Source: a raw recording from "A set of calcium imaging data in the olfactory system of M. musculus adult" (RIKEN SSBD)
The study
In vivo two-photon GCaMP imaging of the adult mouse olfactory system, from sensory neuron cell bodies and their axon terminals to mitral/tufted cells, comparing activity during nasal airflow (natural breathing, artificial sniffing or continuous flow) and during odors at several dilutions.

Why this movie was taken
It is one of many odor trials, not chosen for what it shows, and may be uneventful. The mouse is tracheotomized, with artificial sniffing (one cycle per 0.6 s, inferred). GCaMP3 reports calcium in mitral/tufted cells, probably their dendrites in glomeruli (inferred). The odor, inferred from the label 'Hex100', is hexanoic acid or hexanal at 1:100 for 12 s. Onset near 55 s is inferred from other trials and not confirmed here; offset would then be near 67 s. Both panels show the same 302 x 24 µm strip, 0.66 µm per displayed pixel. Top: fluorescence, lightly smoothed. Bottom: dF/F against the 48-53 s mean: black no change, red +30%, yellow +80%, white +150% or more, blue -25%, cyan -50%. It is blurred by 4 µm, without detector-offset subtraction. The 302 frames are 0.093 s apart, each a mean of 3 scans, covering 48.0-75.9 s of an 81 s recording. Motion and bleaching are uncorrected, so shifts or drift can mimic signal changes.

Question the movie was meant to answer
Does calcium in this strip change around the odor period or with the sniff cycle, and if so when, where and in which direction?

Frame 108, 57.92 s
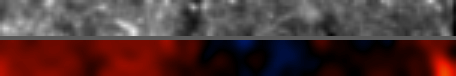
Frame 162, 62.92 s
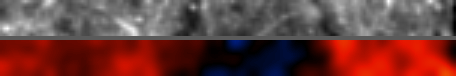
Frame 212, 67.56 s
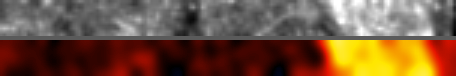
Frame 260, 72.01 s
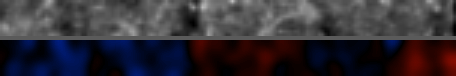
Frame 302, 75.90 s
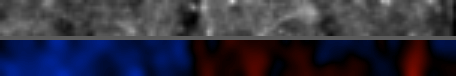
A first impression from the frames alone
A glomerulus-sized territory ramps during odor, then surges as the odor should be ending. Seen: calcium pulses build from about 60 s to near 50%. After 66.8 s the signal goes from 45% to 67% within 0.3 s, peaks near 90% at 68.1 s and is at baseline by 71 s. During the surge the sniff dips almost vanish, although the near side still pulses. The sharp borders and preserved texture favor calcium over movement. The notes report the same sequence in three repeats. Established: off responses after release from suppression are known in other mice. Unusual here is a territory that is already excited, not suppressed, and then gains a larger off component. Inference: candidates are sensory neurons relieved from overdrive or depolarization block as concentration falls, loss of lateral or presynaptic inhibition, or a valve flow transient.

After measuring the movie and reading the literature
Glomerulus-sized patch brightens most when odor stops
In the smell centre of a living mouse, one glomerulus-sized patch slowly built up calcium during a 12-second odor and then nearly doubled its signal around the sniff when the odor should have ended, in four of four repeats of one field; what causes the late surge is untested.

In the olfactory bulb each glomerulus collects one type of sensory input and passes it to mitral and tufted cells. This strip crosses at least four territories that treat the same odor differently. The left follows every sniff and is driven throughout. A narrow edge territory responds at once. The middle is silent during odor. The far band, about 60-70 um wide, is the subject here.

What could not be tested comes first: no blank, other duration, other dilution, valve or flow record, or sensory-terminal recording of this glomerulus exists here. The cause is therefore open.

The observation itself is confirmed in 4 of 4 movies. In the main one far barely responds at first (0.04 dF/F), builds to about 0.43, then jumps to 0.86 and is at baseline by 71 s. The repeats peak at 0.79-0.96. The steepest rise is 11.8-12.0 s after onset in all four, and shifts along when onset is late. The middle rises at about the same time; the left loses its drive one sniff later. With a stated 12 s exposure, offset is the natural trigger. In-plane movement, saturation, repeated frames, frame averaging and bleed-through do not explain it; axial movement is unmeasured.

Far depends on history. At similar left activity it is 0.04-0.07 at onset and 0.73-0.90 at offset, 4 of 4, and it shows no early transient. That speaks against simple instantaneous overdrive. The sniff rhythm in far is not lost, as first described, but shrinks and shifts from ahead of the left to behind it in 4 of 4 trials and 12 of 12 sub-zones. Few cycles support this, and weakening odor could also delay the response.

The best reading is a glomerulus excited but restrained during odor, the restraint weakening slowly and ending with the odor. Restraint is inferred. Against it, far never went below baseline, the surge begins while left is still near full (left lags at onset too), and ramp and surge textures correlate only moderately. Slow sensory overdrive with recovery is the chief rival.

The parts are known. The nearest paper, PMC13066794, reports M/T glomerular OFF responses and suggests release from inhibition. Non-monotonic dose responses, slow facilitating input, with hexanoic acid as an example, and duration-tracking OFF interneurons are also published. Left as new is the combination in one territory with the sniff-phase shift, not found in the passages read. The source paper could not be read, and the label suggests it plots these trials. This is a solid single case, not a rule.

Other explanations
1. Sensory-neuron overdrive or depolarization block relieved as concentration falls. For: high-dose label 1:100; slow recovery could give the ramp; residual odor lasts 1-2 s; later sniff timing fits weakening drive. Against: an instantaneous bell-shaped dose response predicts a transient as odor arrives; far never exceeds 0.061-0.084 in the first 2 s, versus 0.075-0.119 at 2-4 s, 4 of 4. A slow block, or a rise too fast to resolve, remains open. About 0.25; needs axon-terminal imaging.
2. Falling concentration through the optimum of a non-monotonic M/T glomerulus: overlaps the main explanation (PMC11908152 attributes such responses to inhibition); same missing onset transient.
3. Valve or flow transient at offset. Against: left keeps its 0.6 s rhythm, no matching transient in far at onset, neighbors move in opposite directions. No flow record; a brief change at closing cannot be excluded. About 0.08.
4. Fixed 12 s delay after onset. Left and middle change together with far, but duration never varied. About 0.05.
5. Movement, focus, bleaching. In-plane shift is small, borders sharp, baseline recovers, 4 of 4 repeat. Axial movement is unmeasured, and an apparent shift of up to 1 um was returned for the left/middle window, where brightness changes. About 0.02.
6. Bleed from neighbors. Far is the brightest; at 15-19 s its sniff amplitude is 0.003-0.006 while the middle keeps 0.019-0.028. About 0.01.
The remainder is cause unknown.

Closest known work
NEAREST: PMC13066794 (opened, passages read). Mouse M/T glomerular GCaMP imaging; offset gives OFF responses anticorrelated with ON; release of odor-evoked inhibition suggested. Same: post-odor M/T glomerular activation. Differs: ON and OFF ensembles nearly mutually exclusive; here one territory ramps ON and then has a larger OFF. The paper does mention transitions from ON excitation to OFF activation, so this is not a new class.
PMC11908152 (opened): nearly half of M/T glomeruli rise then fall with concentration, explained by inhibition. Predicts a rise as concentration falls; no offset surge in passages read.
PMC8059884 (opened): slow facilitating glutamate input to M/T dendrites, hexanoic acid among examples, and slow rises recruited in weakly responsive glomeruli at high concentration. Same as the ramp; no larger offset surge in passages read; short pulses.
PMC3578271 (opened): juxtaglomerular OFF neurons whose latency follows stimulus duration. Different cells, no ramp.
PMC5890244, PMC7073388 (opened): no matching surge in passages found.
PMC7335155 (search result only): not opened.
LEFT AS NEW: only the combination in one territory, slow ON ramp, larger OFF surge, and the sniff-phase shift between them.

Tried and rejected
Top-panel intensity with gamma undone gives a peak near +215%, but its black level is unknown; the color panel was used. 
Could the processing have made it? Frames average 3 scans (0.093 s, about 6.5 per sniff): this limits timing to about 0.1 s and damps sniff pulses equally before and after offset. The 4 um blur softens borders but cannot create a 60 um territory. The unsubtracted detector offset changes amplitude, not timing. The 48-53 s baseline and 28 s excerpt do not create a surge, but slow earlier drift is unseen. One optical plane, so axial shift is untested.
Sniff phase in the 1.2 s surge from a quadratic fit was unstable, so it was repeated by filter and by smooth-decay fit and sub-zones. A check stopped on a coding error and was rerun as a check.
Ramp and surge pixels correlate only moderately (0.27-0.57; 0.48 in trial-averaged dF), which weakly goes against one uniform source; all three sub-zones ramp and surge, so no two-glomerulus claim is made. 
A late rise in the edge territory was not interpreted, as far signal may leak into it.

